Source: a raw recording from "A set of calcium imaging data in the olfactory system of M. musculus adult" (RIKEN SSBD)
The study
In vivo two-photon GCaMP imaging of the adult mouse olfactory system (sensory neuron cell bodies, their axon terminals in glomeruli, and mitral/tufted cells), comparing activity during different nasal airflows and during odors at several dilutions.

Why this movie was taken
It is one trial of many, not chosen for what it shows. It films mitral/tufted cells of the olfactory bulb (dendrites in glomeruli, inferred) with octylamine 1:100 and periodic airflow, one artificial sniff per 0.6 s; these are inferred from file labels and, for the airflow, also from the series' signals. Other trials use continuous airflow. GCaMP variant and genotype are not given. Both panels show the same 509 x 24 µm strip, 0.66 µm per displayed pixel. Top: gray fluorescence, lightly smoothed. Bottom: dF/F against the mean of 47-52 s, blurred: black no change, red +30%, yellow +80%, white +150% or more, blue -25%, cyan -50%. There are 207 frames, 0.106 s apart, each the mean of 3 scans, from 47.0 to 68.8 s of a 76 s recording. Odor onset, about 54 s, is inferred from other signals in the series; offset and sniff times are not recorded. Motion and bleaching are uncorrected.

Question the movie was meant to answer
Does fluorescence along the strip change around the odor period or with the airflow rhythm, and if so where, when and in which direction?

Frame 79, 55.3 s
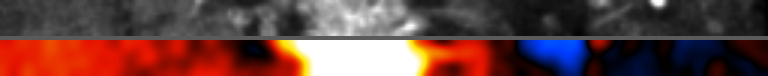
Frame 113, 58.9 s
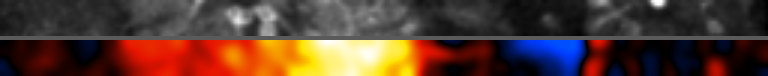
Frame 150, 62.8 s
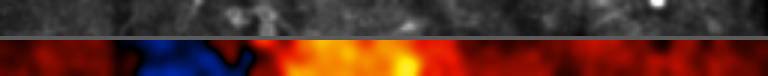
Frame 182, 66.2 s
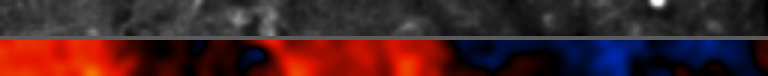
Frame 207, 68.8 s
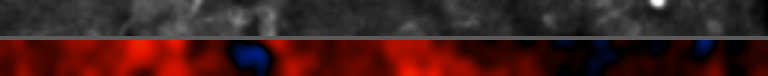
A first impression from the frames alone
Second, slower activation of the strongest glomerulus-sized patch after the odor drive stops. Seen: the patch falls from about +80% (60.7 s) to about +30% (61.3 s), climbs again to about +100% near 62.4 s, then fades over about 5 s. Known: GCaMP decay can slow a fall but cannot make a second rise. Inference: the patch is depolarized anew, by release from inhibition, a second wave of receptor input as odor clears from the mucus, or recurrent excitation in the glomerulus. Earlier notes report a larger rebound in the other periodic trial and a weak or absent one under continuous airflow. That suggests, from very few trials, that pulsed air promotes it.

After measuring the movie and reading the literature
An odor-lit brain patch re-lights after odor
In a mouse olfactory bulb, the patch that responded most strongly to an odor dimmed when the odor drive ended and then brightened again about a second later in three of four trials, strongly in both trials with pulsed air and modestly in one of two with continuous air.

The cause of this event cannot be tested with these movies: there is no odor trace, no receptor-terminal imaging and no block of inhibition. What can be tested is whether the second activation is there, and it is, in 3 of 4 trials of one patch.

The patch just beyond the loop behaves like one glomerulus. It responds to octylamine as a block about 70 µm wide, later but more strongly than its neighbors. When the odor drive ends it gives a last beat near 60.5 s, misses the next while a neighboring region keeps beating, and then lights up again. In the calibrated panel it goes from +87% to +28% at 61.4 s, back to +101% at 62.3 s, and fades over several seconds, as the first reader said.

The rise in the main movie is 99 points in the sniff-averaged gray signal, against at most 28 at the same lag before odor. It is larger in the other pulsed-air trial (340 against 23), modest in one continuous-air trial (44 against 33) and absent in the other. Tissue shift, focus, repeated frames, blur and frame averaging do not explain it, and decay of the indicator cannot make a rise. In both pulsed-air trials the second phase fills the odor-response map and beats at the sniff rate; in the modest continuous-air trial the map match is weaker, 0.45.

The claim that pulsed air promotes it is not established: 2 of 2 trials against 1 of 2, with response size before offset also differing. Rise size follows that remaining response in all four trials (r = 0.98), but this is four points seen after the fact.

My preferred reading, at about 0.4, is that excitatory drive outlasts the odor command and is re-expressed after a pause. Two measurements limit it. Trial 23 rebounds above its pre-offset level, so extra gain or renewed input is needed. And a shared suppression that lifts is a poor fit: the neighbor that dips below baseline in 4 of 4 trials recovers later than the patch does, and the patch itself never dips below baseline. Disinhibition and receptor recovery remain open. A full second odor pulse is unlikely, since the earliest region stays near or below baseline and the odor-suppressed region is not suppressed again, although another region shows one small offset beat in the main movie.

Post-odor activity in mouse glomeruli is known. The nearest paper, PMC13066794, reports OFF patterns anticorrelated with ON patterns. What is left as new is the sniff-paced ON-pause-ON sequence in one strongly excited patch. The source figure could not be seen.

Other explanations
1. Disinhibition or post-inhibitory rebound inside the bulb without residual odor (about 0.25). For: region E, suppressed during odor, jumps up at offset in 4 of 4 trials; regions A and D also jump near 60.8-60.9 s in the main movie (A from about +33 to +92); PMC13066794 proposes release of inhibition for OFF activity. Against: those jumps come at once, C's a second later, and C was excited rather than suppressed.
2. Receptor neurons recovering from depolarization block or adaptation as odor falls (about 0.2). For: strongest patch, declining during odor, delayed return. Against: trial 22, the most complete decline, has no rebound. No epithelial data.
3. A second or leaking odor pulse (about 0.1). Against: B, the earliest region, stays near or below baseline while C rises, and E is not re-suppressed. For: A's +92 beat at 60.76 s in the main movie is a small echo of its onset transient (about +300), though it precedes C's rise and is missing in trial 23. Weak residue is not excluded.
4. Pulsed airflow promotes it: not established. 2 of 2 against 1 of 2, confounded with pre-offset response and probably trial order. Shown only: pulses are not necessary (trial 21, a modest case) and pace it when present.
5. Motion, focus, bleaching, display or averaging (about 0.03): checks.
6. Faster voluntary sniffing at offset (PMC3610170): unlikely; the 0.6 s rhythm is imposed and unchanged.

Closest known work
Nearest: PMC13066794 (opened in passages). Two-photon imaging of mitral/tufted dendrites in glomeruli, awake mice, 5 s odors: OFF activity after odor, suppression of previously active glomeruli, rebound in glomeruli suppressed during odor. Same: site, signal, time window. Differs: their ON and OFF patterns are anticorrelated; here one strongly excited patch pauses and is excited again. Their population statistic does not exclude single glomeruli doing this, so what is left as new is the sniff-paced ON-pause-ON sequence in one patch.
PMC3578271 (opened): OFF juxtaglomerular cells; rebound firing after odor inhibition in 4 of 7 inhibited neurons. Differs: single interneurons, no ON-pause-ON.
PMC3610170 (opened): glomerular mitral/tufted imaging; apparent offset responses from sniff bursts. Differs: airflow imposed here.
PMC8127944 (opened): analyzes 1 s past the plume because rebound after inhibition is expected.
PMC5960692 (opened): post-stimulus calcium responses in fly receptor axons and projection neurons.
PMC6397952 (opened): mitral/tufted spiking selective for concentration decrements.
PMC5890244, PMC5719977, PMC4672005, PMC4219419, PMC8369031 (opened by keyword only): no passage on a post-odor rebound returned; not read in full.

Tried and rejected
Motion, repeated frames, focus and display clipping: none accounts for the rise; clipping hides peak height in trial 23's dF/F panel. Processing: dF/F is a fixed rescaling by a 47-52 s baseline and the 4 µm blur is spatial; the same dip and rise are in the unblurred gray panel. Averaging 3 scans per 0.106 s cannot create a 1 s dip. The excerpt (47-68.8 s) contains the event with margin. The strip is one optical section, so neuropil or cells out of plane may contribute.
Pure indicator decay: fails in 3 of 4 trials.
One common suppression that lifts everywhere: weakened, as B recovers later than C and C never falls below baseline.
Pulsed air as a requirement: rejected by trial 21, with the caution that its rise is modest.
Fifth movie for dilution: not available.

